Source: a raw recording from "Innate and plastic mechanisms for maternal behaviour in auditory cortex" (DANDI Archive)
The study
The authors image calcium in excitatory or inhibitory neurons of the auditory cortex of female mice while playing pure tones, pup distress calls, or calls morphed to be faster or slower. They ask how much of the cortex's sensitivity to pup calls is innate, and how experience with pups and oxytocin shape it.

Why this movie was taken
It is one of many recordings, not chosen for what it shows. Mouse NV54 (C57BL/6) is a virgin female co-housed with a mother and litter, tested for retrieval every 12 h and imaged before co-housing, at first retrieval, 24 h later and 6 days after first retrieval; this is the 6-day session. Pure tones in half-octave steps were played; their times are not stored. Two-photon imaging in vivo of a calcium indicator (type not recorded) in excitatory neurons; a cell brightens as calcium rises with firing. One grey panel, about 3.9 frames per second, 59.14 s, from raw frames 149-382 of 1450. Running mean of 3 frames (0.8 s), which blurs fast changes; light spatial smoothing; fixed contrast, gamma 0.7. No motion or bleaching correction, so shifts of the image can mimic brightness changes. Scale not recorded; the view may be rotated or mirrored.

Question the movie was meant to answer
Which excitatory neurons, if any, change in brightness while tones are played, when, and how strongly?

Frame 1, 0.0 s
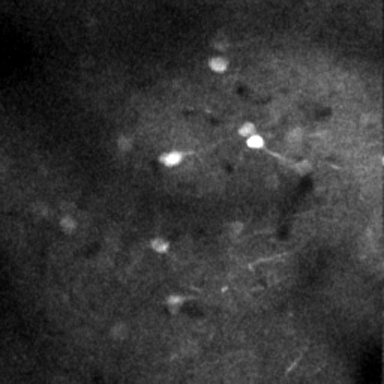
Excitatory neurons of the auditory cortex sit here in a mesh of axons and dendrites, receiving sound-driven input from the thalamus and from one another. When such a cell fires, voltage-gated channels admit calcium, which binds the indicator and raises its fluorescence; pumps and buffers then clear it, typically over about a second. In other recordings from this cortex, a pure tone drives only a sparse subset of neurons, set by each cell's frequency tuning and by local inhibition. The session probes that tuning in a virgin female six days after she first retrieved pups.

At this moment a handful of somata stand out from the diffuse neuropil: a touching pair, one of them saturated and sending out a dendrite, a second very bright cell with its own process, and several dimmer bodies. Short dendrite or axon segments cross the plane, and the dark, unlabelled gaps are probably blood vessels. Most neurons are faint or invisible, as expected if their resting calcium is low. The brightest cells may be firing, but one frame cannot separate that from heavy indicator expression; their evenly filled somata, with no dark nucleus, make high expression or an indicator-filled nucleus plausible. Only rises and falls from this baseline will reveal activity.

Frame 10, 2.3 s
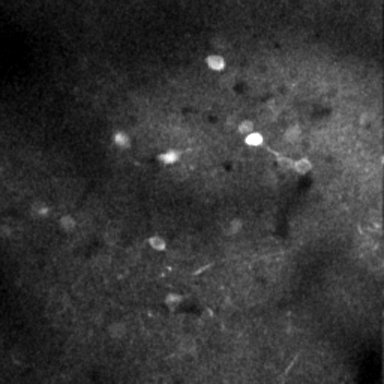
A neuron beside the bright process-bearing cell probably fires now. Barely visible at first, it brightens more than threefold by about 1.5-2.0 s and stays bright, as expected if a spike burst admits calcium faster than pumps clear it. Another bright neuron, beyond the small vessel-like gaps, brightens by about half between 0.8 and 1.5 s. The saturated cell's touching partner rises slightly near 1.0 s and then dims.

Tissue movement is a weaker explanation. The cortex slides by only about an eighth of a soma, the gaps keep their contrast, and dim, steady somata elsewhere do not change. Neighbouring cells also follow different courses: the process-bearing cell fades slowly while its neighbour rises. The neurites that come and go are probably processes of active cells, some with somata outside the plane. The saturated cell itself cannot report further rises.

Ring-shaped somata begin to brighten where that cell's dendrite ends. Their indicator fills the cytoplasm but not the nucleus, so the evenly filled bright cells probably differ in expression or health, or are cut off-centre. Without tone times, neither rise can be called a tone response.

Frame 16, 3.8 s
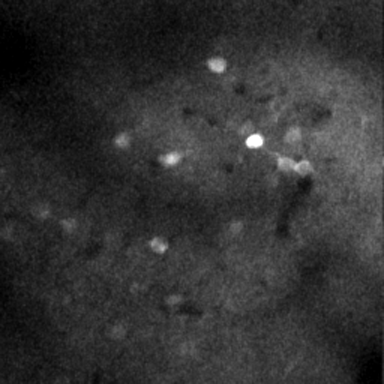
The two touching ring-shaped neurons at the end of the saturated cell's dendrite fire together, most likely in a short burst. The one nearer that cell brightens severalfold from about 2.0 s, its neighbour, already outlined, less than threefold; both peak near 2.8-3.1 s and lose half the rise within about a second. This fast rise and slower fall fits calcium entry followed by clearance, and shared input could synchronise neighbours.

Movement does not explain it well. Both cells peak before the tissue slides slightly at 3.3-3.8 s, the farther cell stays outlined as a ring before and after, and the vessel-like gaps and dim steady somata keep their contrast. The neurites that brighten near the pair and toward the far edge, then fade, may be processes of cells active in the same episode. Another ring-shaped soma appears only faintly and briefly.

Most other cells are losing signal, as if earlier firing were being cleared: the soma beside the lower gap falls by about half, the earlier candidate beside the process-bearing cell dims, and the process-bearing cell itself declines. The ring-shaped pair's response could be driven by a tone, but its timing cannot be tested.

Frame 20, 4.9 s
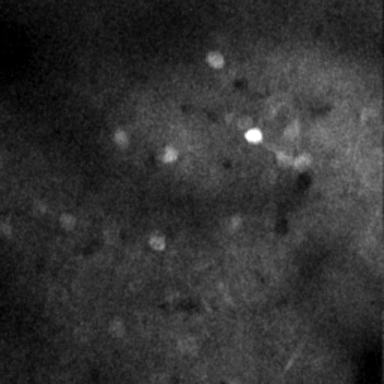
The cortex begins to slide under the microscope, while the active neurons mostly lose calcium; no neuron shows a convincing new rise. All the somata and vessel-like gaps move together by about a third of a cell diameter, mostly in the last half second, probably because the brain shifts with the animal's movements. Averaging over this slide blurs fine structures, which can account for the fading of the process-bearing cell's process and the ragged outline of small gaps.

The ring-shaped pair keeps dimming smoothly from its peak, a course that began before the slide and fits clearance after a burst. The saturated cell's dendrite stays traceable but becomes less sharp; its soma is still clipped, so its own calcium cannot be read. The process-bearing cell holds its level until about 4.6 s and then falls as the slide speeds up, so part of that fall may be blur. A neurite segment remains visible in the distant tissue.

The small isolated neuron below the process-bearing cell holds its brightness to about 4.6 s and shows a darker centre, suggesting that its nucleus excludes indicator.

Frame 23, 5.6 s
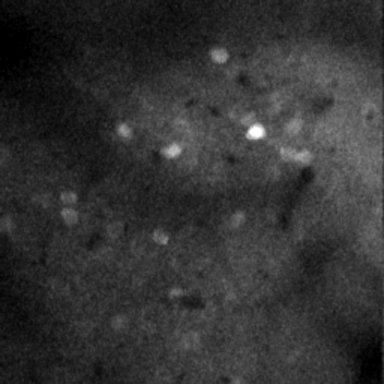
A neuron far to the process-bearing cell's side of the field starts to fire while the cortex is still sliding sideways. It lies against a dim soma: barely detectable at 4.9 s, it is clear by 5.6 s, while the soma it touches changes little until it rises slightly at the end. Calcium entry explains such a selective rise better than movement, because two touching cells share the same displacement and the rising one is not simply uncovered from its neighbour.

Movement is nonetheless real. All the cells slide together by about another third of a soma diameter, and small gaps blur with the averaging. The distant neurite segment disappears, either because calcium in it clears or because it is smeared.

The saturated cell's dendrite can be followed until about 5.4 s, and the cell's rim then drops below saturation, which fits either blur or some clearance. The isolated neuron with the darker centre dims markedly after 4.6 s and the ring-shaped pair continues its decline, both compatible with calcium clearance. No tone time is available to compare with the one new rise.

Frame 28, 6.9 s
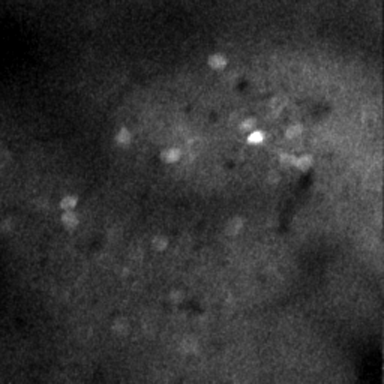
The cortex makes a brief sideways excursion and returns, while one distant neuron completes a calcium rise. The tissue is displaced most at about 5.9-6.1 s, by roughly two fifths of a soma, and is back by 6.9 s. Averaging across this jerk smears the process-bearing cell sideways and thins the isolated neuron with the darker centre; both recover partly by 6.9 s, so those dips are mainly blur, though their overall decline since earlier continues. A slight depth change during the jerk cannot be excluded.

The two touching somata far to the process-bearing cell's side behave differently. The upper one keeps brightening through the excursion and is brightest near 6.7 s, when the tissue has almost returned; the lower one rises about half as much again by 6.4 s. A response that outlasts the movement is more likely calcium entry, and it could accompany the movement itself, because in other studies locomotion changes auditory cortical activity (PMC10499203).

The saturated cell's touching partner roughly doubles from 5.6 to 6.7 s and stays above its earlier level, again suggesting some firing. A small soma beside the lower vessel-like gap brightens modestly and fades. None of these can be matched to a tone.

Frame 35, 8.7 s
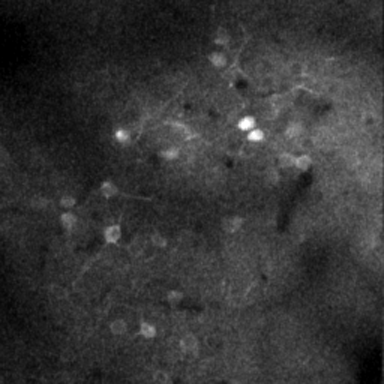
Several neurons now fire in turn within about two seconds, each with its own onset. The saturated cell's partner is the strongest: it rises about threefold from 7.4 s to saturation by 8.2-8.4 s and stays bright. A neuron beyond the lower gap brightens from almost nothing between 7.4 and 8.2 s. The isolated neuron beside the process-bearing cell jumps about threefold at 8.2-8.7 s, and a ring-shaped soma with several processes and a neuron with a long thin dendrite begin to rise at the same time.

Dendrites light up with their somata, because spikes invade dendrites and open calcium channels there; in visual cortex, somatic and dendritic calcium signals are tightly coupled (PMC6974354). The short neurite bundle between the saturated cell and the isolated neuron is bright already at 7.2 s, peaks near 7.7-8.2 s and fades by 8.7 s, so it probably belongs to another active cell.

The cells barely slide, and the gaps and dim steady somata keep their contrast, so a moving focal plane explains these staggered rises poorly. They resemble a spreading or loosely shared population response, but cannot be tied to a tone.

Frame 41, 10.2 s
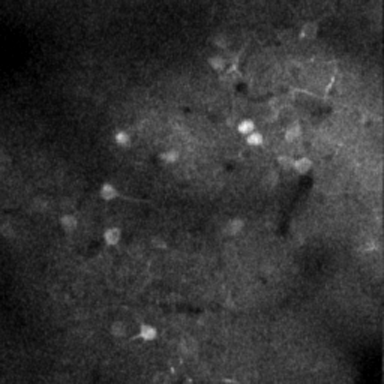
The neurons recruited a moment ago reach their peaks and begin to clear calcium, while one fires again. The isolated neuron beside the process-bearing cell and the ring-shaped soma with several processes peak near 9.2 s and are clearly dimmer by 10.2 s; the ring keeps its dark nucleus throughout. The neuron with the long thin dendrite rises to a plateau from 9.2 s with its dendrite distinct. Such quick rises with slower falls fit spike bursts followed by clearance.

The neuron beyond the lower gap gives the clearest repeat: it falls by about a third by 9.2 s, then more than doubles to a higher peak at 10.0-10.2 s, its short process brightening with it, while its faint neighbour does not rise. A second burst before the first has cleared explains this summation, and calcium entering the process accounts for its brightening.

The saturated pair dims slowly, suggesting that its calcium is falling, or that firing continues at a lower rate. The soma beside the lower gap fades, and the neurite bundle is gone. New neurites and a ring-like soma light up beyond the saturated pair at about 10.0-10.2 s. None of this can be assigned to a tone.

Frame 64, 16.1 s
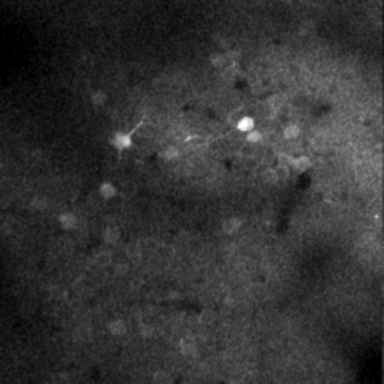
The two strongly labelled touching neurons fire at different times, so they trade brightness. The partner farther from the ring-shaped neurons loses its calcium signal from 10.2 s and is almost dark by 14-15 s. Its neighbour rises instead at 11.3-11.8 s, saturates, brightens its dendrite toward the ring-shaped pair at 12.3-13.3 s, and then declines. At 15.1-16.1 s the partner fires again, rising from near background to saturation in about a second while its neighbour keeps clearing.

Other cells take separate turns. A previously unseen neuron rises at 11.8-12.8 s and then loses half its signal in about two seconds. The long-dendrite neuron fires again at 13.3-14.6 s, soma and dendrite together. At 14.8-15.9 s a soma with branching processes brightens against the isolated neuron beside the process-bearing cell; it lies slightly lower, so these are probably two overlapping neurons. A short neurite between them and the touching pair flares at the same time.

The neuron beyond the lower gap declines smoothly over several seconds, as expected for clearance. The cortex slides very little and its gaps and dim somata stay constant, so independent firing explains these alternations better than changing depth. None can be tied to a tone.

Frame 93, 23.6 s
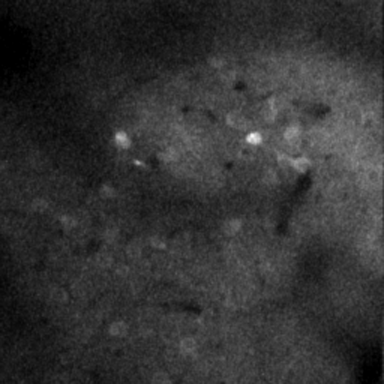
Calcium in the recently active neurons clears, and several fire again in sequence. The partner farther from the ring-shaped pair stays saturated to about 18.4 s and then decays to near background by 22.8 s. The other touching neuron is dim at first, recovers from 18.4 s to a peak near 21.2 s without saturating, sags, and rises again by 23.6 s. Two neighbours following such different courses probably fire independently.

The overlapping pair beside the process-bearing cell shows the same independence. The soma with branching processes peaks at about 16 s and fades; the other jumps at 17.2 s and again at 20.7-21.2 s, falling over the next second or so each time. A short neurite beside them starts to brighten at 19 s, earlier than the second jump, peaks at 20.7 s and is still visible at 23.6 s, so it probably belongs to another cell. The neuron beyond the lower gap gives a small rise at 18.2 s.

The isolated long-dendrite neuron below them is nearly dark by 20.5 s, rises about fourfold at 22.0 s with its dendrite, and halves by 23.6 s, as a modest burst would. Lateral movement is negligible and the vessel-like gaps hold steady. No tone can be assigned.

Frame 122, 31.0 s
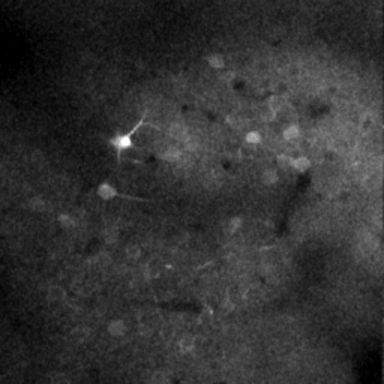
Two clear population episodes occur, the first in neurons that had fallen quiet. Between 23.6 and 24.8 s the saturated cell roughly doubles, its touching partner rises from near background, and a distant ring-shaped soma brightens about fourfold; a small lower neuron follows by 25.1 s. All then decline over one to several seconds. Shared input would explain the common onset, and the dim steady somata and vessel-like gaps change little with it.

Around 27.1-28.2 s a short neurite between the twin somata and the saturated cell flares strongly, with a fine process running toward that cell. An active dendrite or axon is likely, although its soma is not identified.

At 29.5-31.0 s the lower of the twin somata beside the first process-bearing cell fires. Its dendrite shows first, then the soma rises about sevenfold to saturation with a branch visible, while its overlapping neighbour stays dim. The long-dendrite neuron below rises at the same time, about fourfold, and neurites in the lower tissue light up. Such a global dendritic signal fits a spike burst. Neither episode can be tied to a tone.

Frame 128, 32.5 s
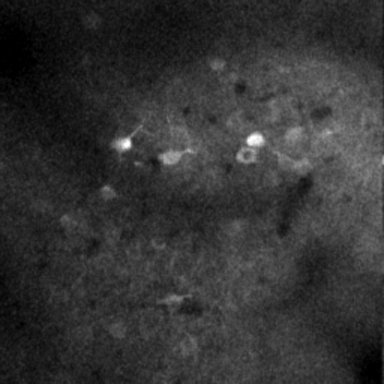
At least four neurons begin to fire almost together at 32.0-32.5 s, the sharpest shared onset so far. The bright cell of the touching pair rises again and its dendrite toward the ring-shaped pair returns. A ring-shaped soma with an indicator-poor nucleus emerges against it, the process-bearing cell between the twin somata and the touching pair brightens with its short process, and the soma beside the lower gap appears with a thick process. Common synaptic drive could recruit such a scattered set within about a third of a second while neighbours stay quiet.

Filling of the cytoplasm with calcium-bound indicator outlines a dark nucleus without any change of focus. The tissue slides by only about a tenth of a soma, and the vessel-like gaps and dim steady somata keep their contrast, so movement is an unlikely cause.

Until then, activity was subsiding. The lower twin soma stays near saturation while its branch fades faster, perhaps because thin dendrites clear calcium sooner. The long-dendrite neuron below it dims and loses its process, and neurites in the lower tissue fade. The new response could be sound-driven or spontaneous; no tone time is available.

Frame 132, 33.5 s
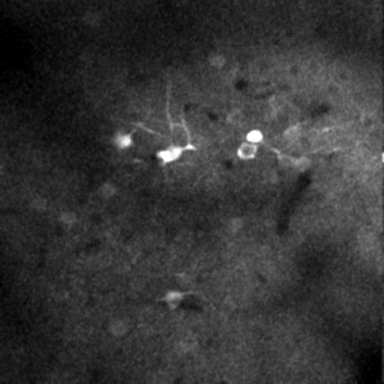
The neurons that started together reach their peaks, and calcium spreads through their dendrites. The process-bearing cell, lying between the twin somata and the touching pair, rises to saturation by 33.3-33.5 s, roughly eight times its quiet level. Its short process, the branches rising above it and a fine process below brighten with it. Back-propagating action potentials open calcium channels in dendrites as well as the soma, and in visual cortex the two compartments' signals are highly correlated (PMC6974354). The averaging stretches any faster onset, and clipping hides the true peak.

The ring-shaped neuron touching the saturated cell brightens strongly around a still-dark nucleus, peaking near 33.3 s. The soma beside the lower gap fills out and plateaus, and the saturated cell approaches its ceiling. Meanwhile the lower twin soma dims and the long-dendrite neuron below keeps declining, so brightness does not change uniformly across the field.

Movement stays small and the vessel-like gaps remain constant, which favours a genuine burst shared by these cells. It is one of the strongest responses in the recording so far, but it cannot be linked to a tone.

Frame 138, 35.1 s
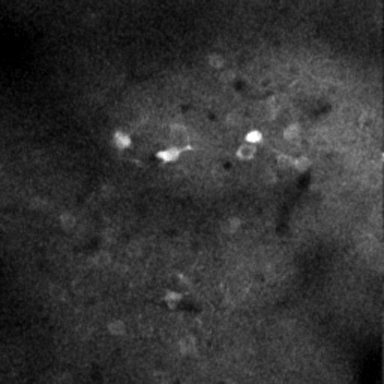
The group that fired together now clears its calcium. The process-bearing cell leaves saturation gradually from about 34.3 s and its rising branches fade before its short process and soma, as expected if thin dendrites extrude calcium faster. The ring-shaped neuron touching the saturated cell loses half its rise in a little over a second while its nucleus stays dark, and the soma beside the lower gap declines by about a third. Their decays differ in speed but follow the same sharp onset, which supports earlier spiking in all three.

The saturated cell stays bright, so it probably continues to fire, although clipping hides its course.

One neuron moves the other way. The upper of the twin somata rises from dim at 34.3 s to more than twice as bright by 35.1 s, while the lower twin keeps fading; the pair therefore appears to fill out, but two cells are exchanging activity. Several faint distant somata become outlined as the surrounding signal falls. The cortex hardly moves and its vessel-like gaps keep their contrast. The timing of neither the decline nor the new rise can be compared with a tone.

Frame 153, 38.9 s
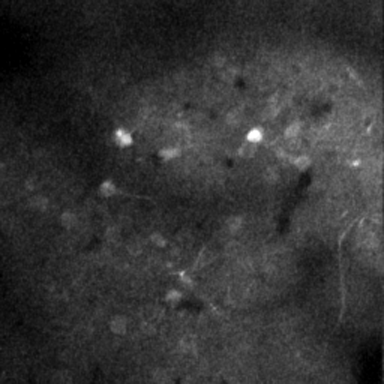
Two neurons fire together near the lower gap and give textbook calcium transients. The small neuron between the process-bearing cell and the gap is almost dark until 36.1 s, rises to a peak by 37.4 s, loses half its signal in about a second and is a dim soma by 38.9 s. The soma beside the lower gap, still partly bright from its earlier burst, rises about 2.5-fold over the same second, gains a visible process, and fades similarly. A shared input followed by clearance fits both.

Activity then passes to other cells. From 37.4 to 38.4 s the upper and lower twin somata brighten again, the long-dendrite neuron rises with its dendrite, and branching neurites above the lower gap and a long curved process light up. Each probably reports calcium in an active neuron or its processes.

The process-bearing cell and the ring-shaped neuron touching the saturated cell continue to dim, apart from small pauses, while the saturated cell stays high. Opposite, staggered courses with constant vessel-like gaps and almost no slide argue against a shift of the focal plane. Nothing can be tied to a tone.

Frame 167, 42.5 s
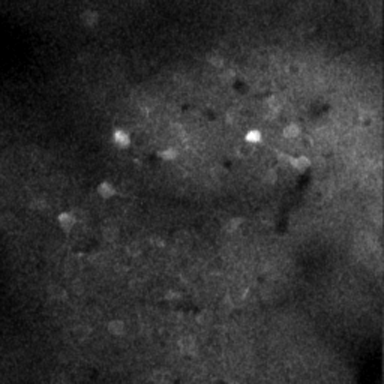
The upper of the twin somata fires most strongly here. Already bright at 38.9 s, it rises by another half to saturation at 39.4-40.7 s and then declines by about a third by 42.5 s, while its lower partner falls steadily from 39.9 s. The saturated cell stays near its ceiling with its dendrite visible, then eases.

The small neuron between the process-bearing cell and the lower gap fires again. It more than doubles from 39.4 s to a peak at 40.5 s, lower than its previous transient, and fades to a faint outline over two seconds. A second, weaker burst followed by clearance fits, and the steadier long-dendrite neuron nearby shows that the change is not shared by every cell.

A distant soma beyond the long-dendrite neuron rises about threefold at 40.0-41.0 s and dims only partly. A bright neurite spot beneath it appears slightly earlier, perhaps its own dendrite or an input's process. Meanwhile the branched neurites above the lower gap and the long curved process fade. The gaps and dim somata remain constant and the slide is small, so calcium is the likelier cause. No rise can be assigned to a tone.

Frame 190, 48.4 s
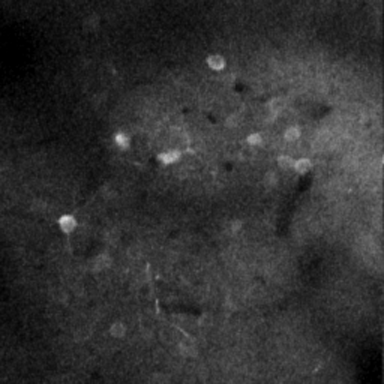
The interval is quiet at first, then recruits several neurons in succession. A ring-shaped soma far below the long-dendrite neuron flares at 44.3-45.1 s and loses half its rise within about half a second, as a neurite near the lower gap and a bright dendritic branch point above the twin somata light up too. A shared, brief burst would explain this.

A stronger episode follows at 46.1-47.4 s. The ring-shaped neuron beyond the small vessel-like gaps, outlined all along, brightens almost fourfold around its darker nucleus and then declines slowly. The upper twin soma more than triples and saturates, and the process-bearing cell more than doubles, with its short process and rising branches filling as well. At 48.1-48.4 s a far isolated neuron rises steeply and gains a process, alone among its neighbours.

The touching pair's bright cell loses more than half its signal over these seconds, so its sustained firing has probably eased. Long neurites near the field's edge appear and are replaced by others beside the lower gap. The vessel-like gaps and dim steady somata keep their contrast, which favours calcium signals over refocusing. No tone response can be assigned.

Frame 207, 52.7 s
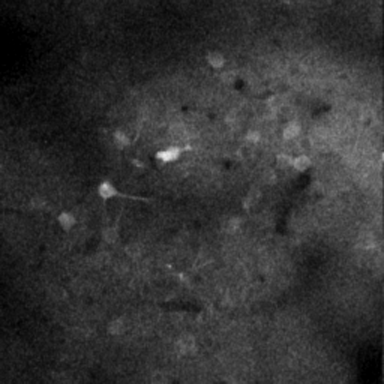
Three neurons fire one after another while the rest clear. The far isolated neuron peaks at about 48.6-48.9 s, loses half its rise in little more than a second and keeps falling, with a dendrite visible near its peak. The process-bearing cell then rises more than twofold from 50.2 s, saturates by 50.7-51.2 s and declines by about a quarter by 52.7 s. Its rising branches, a long neurite above and a fine process below brighten with it and fade before the soma, as they did during its earlier burst; the repeated pattern is what one cell's dendritic tree would show whenever it fires.

The long-dendrite neuron follows, from nearly dark at 51.2 s to bright by 52.2-52.7 s with its dendrite distinct. Branched neurites near the lower gap show weakly at 48.9-49.9 s and fade.

The upper twin soma and the ring-shaped neuron beyond the small gaps dim steadily, the latter's nucleus becoming less distinct as its cytoplasmic signal falls. The cortex slides little and its gaps and dim steady somata stay constant. Spike bursts with calcium clearance explain the sequence best, but none can be tied to a tone.

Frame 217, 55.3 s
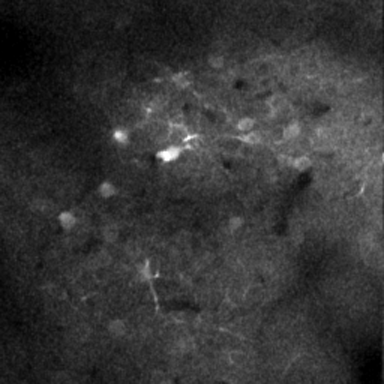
A large, staggered burst of activity builds across the neurons and dendrites around the process-bearing cell. Beside the lower gap a branched structure, probably a small soma or dendritic branch point, rises from 53.3 s to a plateau near 54.8-55.0 s. A branch point above the twin somata brightens briefly at 53.5 s. The saturated cell's touching partner, quiet for many seconds, fires from 54.3 s and peaks at 55.0 s. Then the process-bearing cell nearly doubles to saturation, the upper twin soma more than doubles, and a bright neurite beside the process-bearing cell rises severalfold by 55.3 s, along with branches around it.

Before this burst the process-bearing cell was clearing calcium, to a minimum near 54.3 s, and the long-dendrite neuron was dimming and losing its dendrite. A slide of less than a tenth of a soma blurs the field slightly around 54.0 s, which may exaggerate that loss.

The dark gaps and most dim somata keep their contrast during the burst, so refocusing is unlikely to cause it. Recurrent excitation or a shared input could recruit these cells in turn; nothing ties the burst to a tone.

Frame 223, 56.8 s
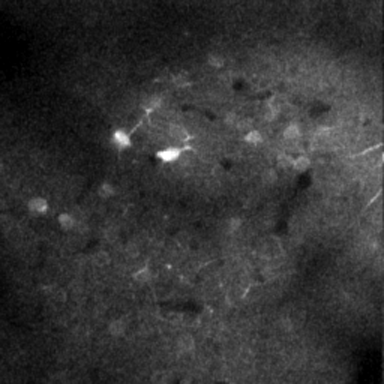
The burst peaks and spreads to the second of the twin somata. The upper twin is saturated at 55.6-55.8 s and begins to fade as the lower twin rises about threefold, from 55.6 to 56.6 s. Between 55.8 and 56.1 s the dendritic shaft joining this soma to the already bright branch point also lights up and stays visible. Calcium entering soma and shaft together, as spikes invade the dendrite, explains both changes; the soma seems to broaden because the two overlapping cells are now bright at once.

The process-bearing cell remains saturated, so its own calcium cannot be read, while its rising branches and the bright neurite beside it fade after about 55.8 s. The saturated cell's partner clears back to near background by 56.8 s as that cell itself starts a slow rise. The branched structure by the lower gap also fades, and straight neurites appear at the far edge.

A far neuron beyond the isolated pair joins late: barely visible at 55.3 s, it rises about fourfold by 56.1-56.3 s and stays bright while its neighbour dims. A spike burst would do this in one cell alone. No tone can be assigned.

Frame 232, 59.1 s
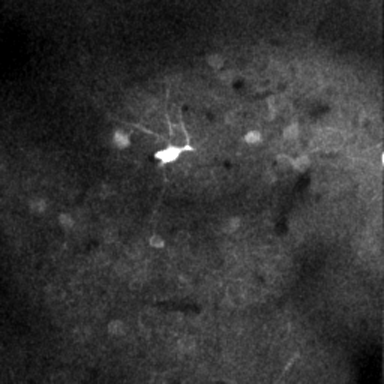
The process-bearing cell fires again before its calcium has cleared. It eases until 57.9 s, then returns to saturation at 58.4-58.9 s as its two rising branches, a long neurite above and a fine process below brighten. This is the same dendritic tree that filled during its bursts near 33.5 and 50.7 s, as expected if spikes from one cell repeatedly invade its processes. The fine process, perhaps its axon, runs toward a small ring-shaped neuron by 59.1 s, but this does not show a contact.

The saturated cell, dim for the past several seconds, nearly doubles from 56.8 s to a peak at 58.4 s and then eases. The small ring-shaped neuron, probably the one that flared at 36.9 s, brightens slowly from 57.3 s to the end, with no fall yet to define a transient.

The twin somata and the far neuron lose roughly half their signal and the dendritic shaft fades, as expected for clearance after the preceding burst. The vessel-like gaps and dim somata remain constant and the tissue hardly moves, so these opposite changes are best read as separate cells firing and recovering. The movie ends without any tone time to test them against.

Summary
Excitatory neurons of auditory cortex receive sound-driven thalamic and local input. Their spikes admit calcium, which brightens the indicator until pumps and buffers clear it. Here many neurons give such transients, some of them repeatedly: brightness typically rises within about 0.5-1 s, near the limit set by the averaging, and usually halves over about 0.5-3 s. Dendrites and branch points fill with their somata, as in visual cortex (PMC6974354).

Movement is a minor contributor. The cortex slides by up to two fifths of a soma at 4.9-6.9 s, which blurs cells, but later by only a fraction of that. Vessel-like gaps and dim, steady somata keep nearly constant contrast, while neighbouring cells rise and fall independently. Somata also change relatively little with a few microns of depth shift (PMC7318612). A small depth change during the early slide cannot be excluded.

The first process-bearing cell, bright at 0.0 s, is the one between the twin somata and the touching pair. The second bright, process-bearing body, beside it, is probably two overlapping neurons with separate activity, the lower one carrying the dendrite seen at 15.1 and 31.0 s.

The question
Many neurons change with calcium-like courses. The ring-shaped pair fires together at 2.0-3.1 s and does not repeat that response. The saturated cell, its partner and a ring-shaped soma rise at 23.6-24.8 s; the lower twin and the long-dendrite neuron at 29.5-31.0 s; the process-bearing cell (about eightfold), a ring-shaped neuron, the saturated cell and the soma beside the lower gap at 32.0-33.5 s. The small neuron and the soma beside the lower gap rise at 36.1-37.4 s, the small neuron again at 40.5 s; a ring-shaped neuron, the process-bearing cell and the upper twin at 46.1-47.4 s; and the largest staggered episode runs from 53.3 to 56.6 s. Saturation makes the strongest amplitudes minimum values. Without tone times, none can be called a tone response, and the onsets show no detectable regular rhythm. Cells without visible change may still have fired.

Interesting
1. Scattered neurons start within about a third of a second at 32.0 s, then fade at their own rates. Shared thalamic or recurrent input, or a tone, could recruit them. The shared onset is clear, its cause is a guess. In other work, even the same tone activates different sparse ensembles on each repeat (PMC12685297). Logged tone times and repeated presentations would test this.

2. Some bright somata look evenly filled, while others are rings with indicator-poor nuclei. Nucleus-filled neurons in other work respond less (PMC9699699). Here filled-looking cells still give large transients, and an off-centre cut looks similar. Depth stacks, repeat imaging and nuclear staining would separate these.

3. A far neuron fires while the cortex slides at 4.9-6.7 s. In other studies locomotion, on average, suppresses auditory cortical activity (PMC10499203), so the coincidence may be chance or a cell excited by movement. I am confident of the slide but guessing about behaviour. Video of the animal alongside a structural marker would test it.

